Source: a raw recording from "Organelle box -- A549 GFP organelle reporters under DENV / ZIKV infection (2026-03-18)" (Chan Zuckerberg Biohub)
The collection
Live A549 human lung adenocarcinoma cells, each well carrying one GFP-tagged organelle marker, were imaged in 3D every 6 h on a spinning-disk confocal in four conditions: two uninfected replicate wells, dengue virus and Zika virus. With this marker there are 16 uninfected, 9 dengue and 8 Zika fields.

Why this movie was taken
It is one uninfected control field (well A5), for comparison with infected wells. It was not chosen for what it shows and may be uneventful. Left panel: GFP-tagged ATP1B3, a marker for plasma membrane, as a maximum projection that may not span the cells' whole depth; it is reduced in size, shown with gamma 0.7, and the brightest parts can saturate. Right panel: label-free phase of the same field, one plane, reconstructed from brightfield. Scale 0.353 µm per pixel. Only 4 frames, at 0, 6, 12 and 18 h after the first, so cells can move, divide or detach unseen between frames. No virus was added to this well. Contrast is fixed; bleaching, drift and focus are not corrected. Predicted nucleus and membrane channels are not shown.

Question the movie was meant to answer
Without virus, what do the ATP1B3 signal, cell shape and cell coverage look like over 18 h, and do they change?

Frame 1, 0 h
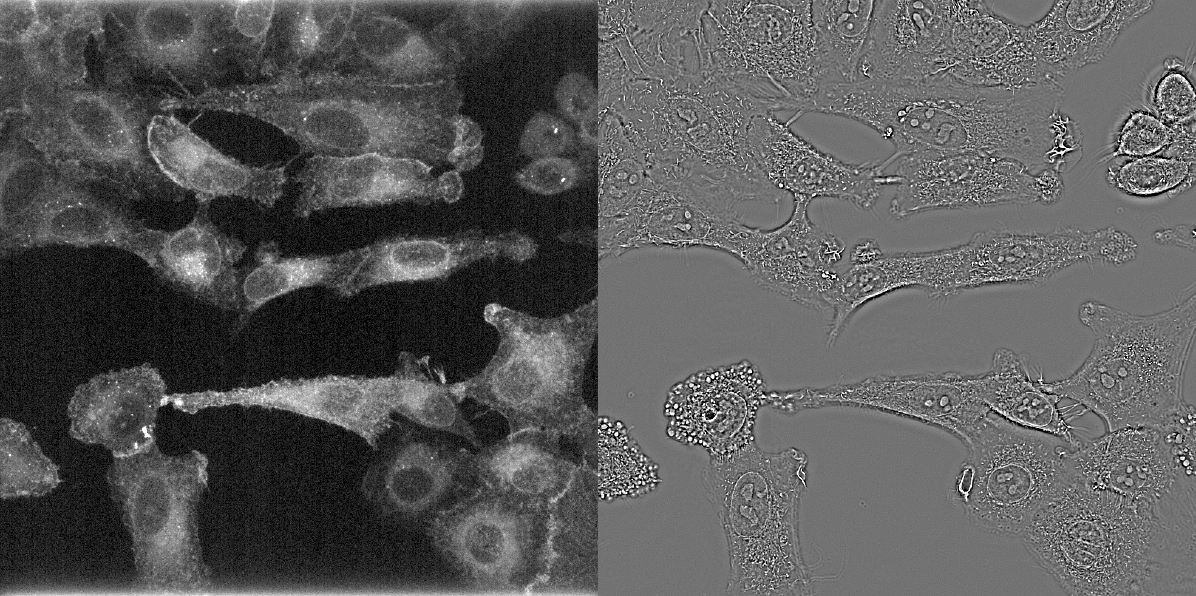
These are A549 lung adenocarcinoma cells carrying GFP-tagged ATP1B3, the β3 subunit of the Na⁺/K⁺-ATPase. Known biology says the β subunit is N-glycosylated, folds and pairs with a catalytic α subunit in the ER, that only assembled pairs leave for the Golgi (PMC8192048), and that they then reach the plasma membrane, where the pump trades three Na⁺ out for two K⁺ in per ATP. Dengue and Zika remodel ER membranes, so this virus-free well tests how much marker distribution, cell shape and coverage change through growth and migration alone.

At the start the culture is subconfluent: cells form a loose sheet at the top and scattered groups below, with bare substrate over roughly a third of the field. ATP1B3 outlines cell margins and thin processes, but it also rings nuclei, fitting the nuclear envelope and ER, and fills a patch beside several nuclei, probably Golgi. Much of the tagged protein therefore seems to be in the secretory pathway, although projection adds membrane above and below the cell body to the interior signal.

Most cells are flat, with clear nucleoli. Elongated cells with tapering tails and fine fibres bridging to neighbours suggest migration. A compact cluster at the upper right is less spread and carries weak ATP1B3 apart from one or two bright spots beside the nuclei. Two cells at the lower left, and probably a third at the right edge, are studded with refractile granules, most obvious at the rim: possibly vacuoles, lipid droplets or surface blebs, perhaps from stress.

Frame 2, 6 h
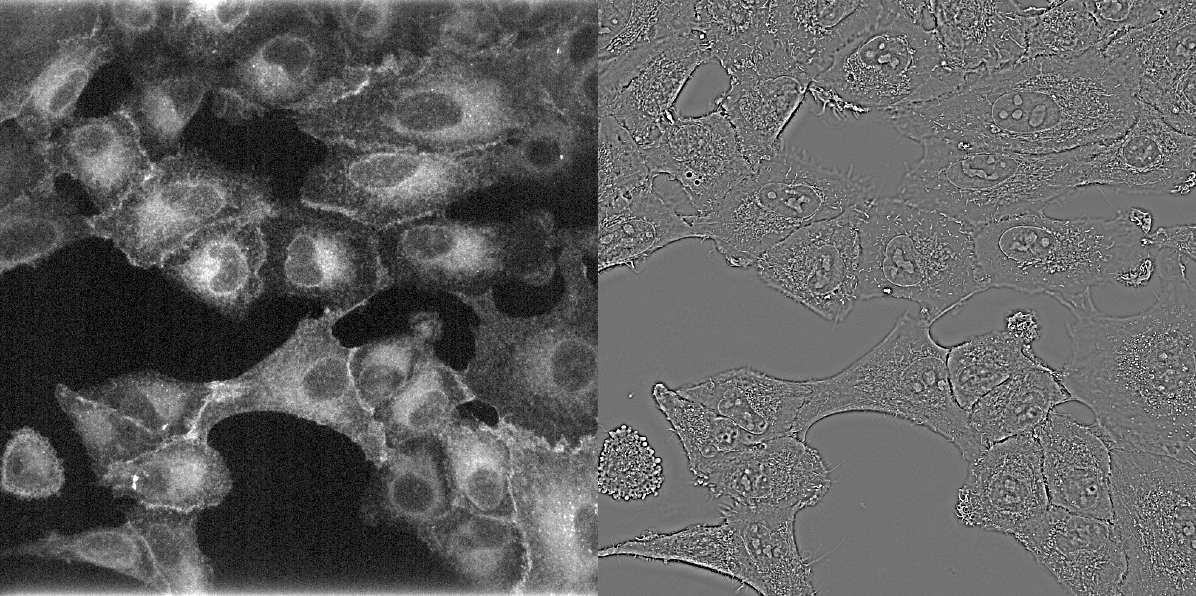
The cells have spread, migrated and probably divided into a more connected sheet. Flat cells now occupy much of the bare right side, and a broad cell spans toward the upper sheet, leaving smaller gaps around the lower groups. Small, closely paired cells at the lower left and beside the spanning cell could be recent daughters, but no mitosis was caught and migration into the field would also add cells.

ATP1B3 now traces many new cell-cell borders as bright lines. Two apposed, upright membranes seen edge-on would give this without more pump at the surface. The perinuclear pool persists. In two neighbouring cells it sits in the hollow of an indented nucleus, fitting a Golgi gathered around the centrosome.

The compact upper-right cluster has broken up, and at least one of its cells probably flattened into the sheet: a spread cell there has the same weak ATP1B3 and a single bright spot beside its nucleus. One granular cell remains, isolated and rounder, suggesting poor adhesion or stress. The other is no longer recognizable as granular, but a flat cell near its old place carries similar bright ATP1B3 clumps, so it may have respread and lost its granules within six hours; clumps passed to a neighbour are the alternative.

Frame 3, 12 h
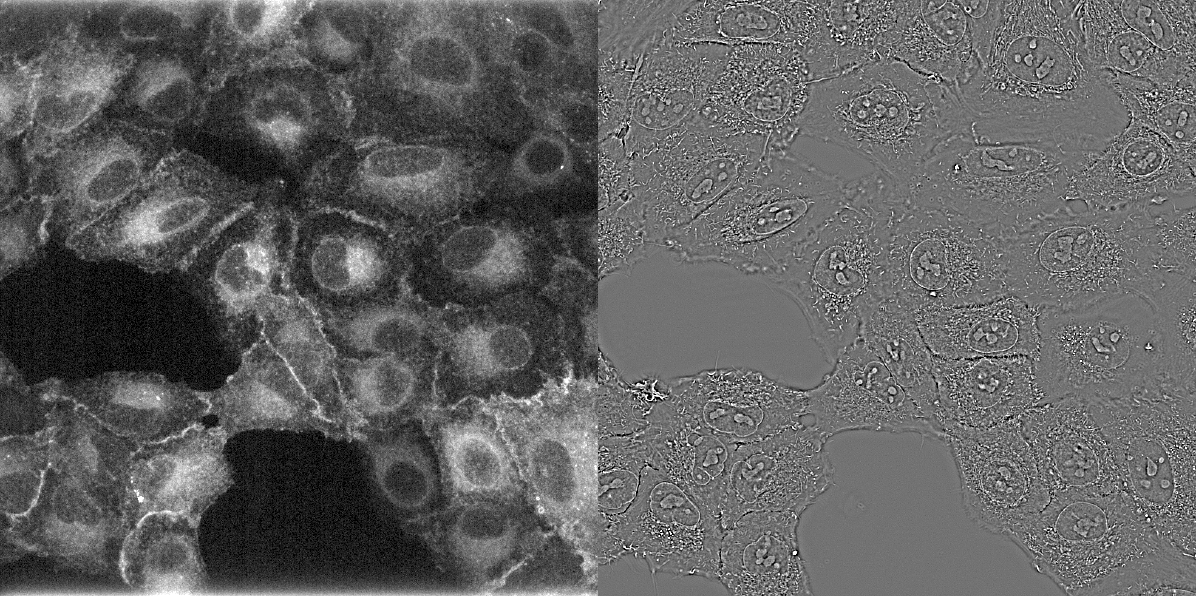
The cells have joined their separate groups into a nearly continuous sheet, closing the space beneath the central row of cells and leaving two main openings. The broad spanning cell probably divided: where it had one nucleus, two smaller cells now lie side by side, separated by a straight ATP1B3-lined border. Mitosis went unseen, so a neighbour moving in remains possible. The cells around the openings have smooth, concave free edges, which could reflect contractile actin under tension, though actin is not labelled.

ATP1B3 keeps both its pools, at cell borders and around nuclei. In the two neighbours with indented nuclei, the probable Golgi still fills the hollow; in the left one it has moved to the nucleus's other side, so nucleus and Golgi may have rotated together as the cell met new neighbours.

The isolated granular cell is gone and flat cells occupy its place. It may have detached or respread; death cannot be inferred.

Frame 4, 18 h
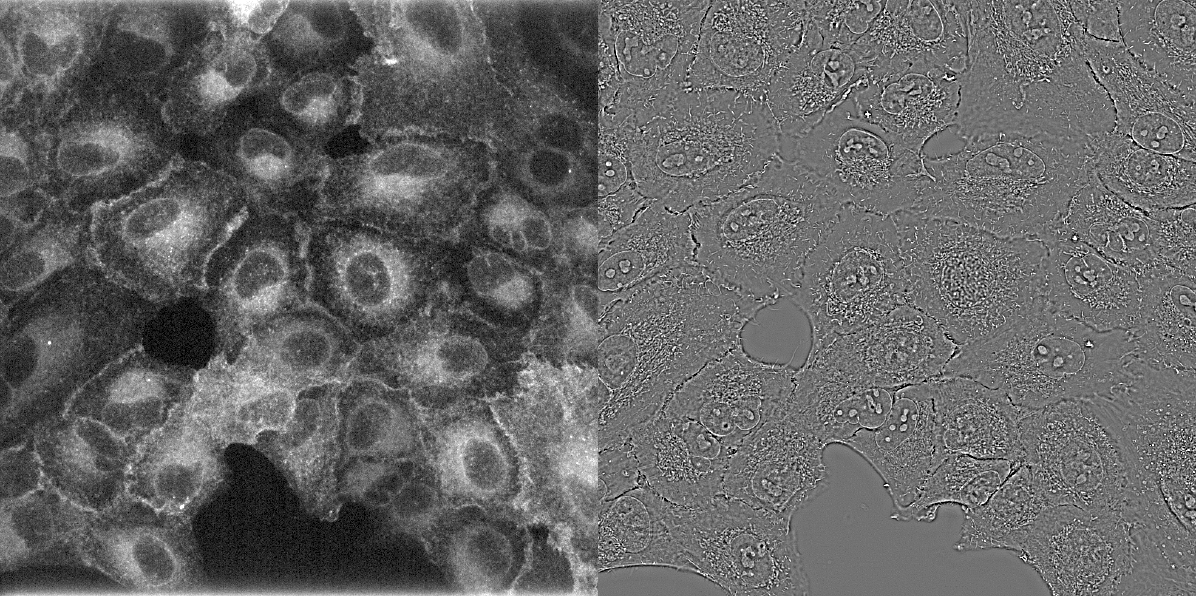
The cells have closed most of the left opening, from about 2,900 to 450 µm² within the field, largely by spreading: a broad, flat cell with faint ATP1B3 now covers its left side, while neighbours converge on a small round hole. Crawling therefore probably did most of the work, although the smooth rim still fits actin tension. The lower opening persists but has shrunk by roughly 40%, with one cell extending a ragged protrusion into it.

Between the openings, a bright cell with an irregular edge appears to overlap its neighbours, which would stack membranes in the projection and raise ATP1B3 signal without more protein. It is about as bright as the spanning cell at 6 h, so a strongly expressing lineage is also possible.

The cells also seem to be cycling. Near the right margin, two nuclei separated by a border lie where one nucleus sat, and beside the lower opening two small, tall-edged cells occupy the place of one round nucleus: probable but unseen divisions. In the former indented pair, the left nucleus is now more oval with its probable Golgi below. The right cell may be entering mitosis: its compact ATP1B3 patch has become a ring around a round nucleus, and the clear nucleoli have given way to coarse granules, as condensing chromosomes would look. In RPE1 cells the Golgi is compact in G1 and largely encircles the nucleus by G2 (PMC7290758). A focal plane just off the nucleus could also blur the nucleoli, so prophase is not proven. Perinuclear organization thus changes without virus, while border and perinuclear pools persist.

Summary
ATP1B3 is the β subunit of the Na⁺/K⁺-ATPase; it is known to pair with the α subunit in the ER and travel through the Golgi to the plasma membrane. In these A549 cells, the tagged protein outlines margins and fine processes but also surrounds nuclei and fills juxtanuclear patches, probably ER and Golgi.

At 0 h the cells form a loose upper sheet and scattered groups, many elongated with tapering tails. By 6 h they have spread over bare substrate and joined, and ATP1B3 lines new borders. By 12 h they form a nearly continuous sheet with two main openings and smooth concave free edges. By 18 h a broad flat cell covers much of the left opening, leaving a small hole, while the lower opening persists, reduced by roughly 40%.

Spreading and crawling probably did most of this. Division probably added cells: several close pairs appear where single nuclei sat, and one cell at 18 h looks like prophase, but no later mitotic stage was caught and immigration could contribute. Of two granular cells at the lower left, one may have respread by 6 h; the other is lost by 12 h, fate unknown.

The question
Partly answered. Without virus, coverage rises from roughly 65% at 0 h to 78%, 86% and 95% at 6, 12 and 18 h (a few points either way with the threshold), and cells change from elongated, scattered forms to flatter, more polygonal neighbours. Coverage also rises over 18 h in three other uninfected fields, one from this well and two from the replicate well, though those two stay sparser. ATP1B3 keeps border and perinuclear pools in all four frames; bright border lines, already present at some contacts at 0 h, appear at new contacts from 6 h, and the perinuclear pool shifts around individual nuclei. Brightness varies strongly between cells, but the typical signal over cells does not fall.

The movie cannot say whether ATP1B3 abundance or surface delivery changes: projection stacks membranes, bright areas may saturate, and bleaching and focus are uncorrected. Six-hour gaps hide division and death. Infected wells need comparison at matched coverage.

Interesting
1. Two neighbouring cells hold a bright ATP1B3 patch in an indented nucleus at 6 and 12 h; by 18 h the left nucleus is more oval, and in the right cell ATP1B3 rings a round nucleus whose clear nucleoli have been replaced by coarse granules. The right cell may be in late G2 or prophase, since the Golgi of RPE1 cells is compact in G1 and largely encircles the nucleus in G2 (PMC7290758); a compact Golgi and centrosome may also dent the nucleus reversibly. Moderate confidence in the pattern, low to moderate in the cause, since identities were followed across gaps and focus could hide nucleoli. Test: DNA, Golgi, centrosome and lamin markers, a cell-cycle reporter, faster imaging, nocodazole.

2. Some cells, at the lower right from 6 h and between the openings at 18 h, show bright, widespread ATP1B3 and ragged edges, over twice the typical signal at 6 and 18 h. They may overlap neighbours, or carry more tagged protein or more of it at the surface. The difference is clear, the cause uncertain. Test: z-sections, surface staining against total GFP.

3. Free edges are smooth and concave at 12 h, yet one cell sends a ragged protrusion into the lower opening at 18 h. Contractile cables and crawling may coexist; in other epithelia, concave edges favour purse-string movement and convex edges crawling (PMC12527913). Low to moderate confidence. Test: actin and myosin imaging, laser cuts, myosin or Arp2/3 inhibition.

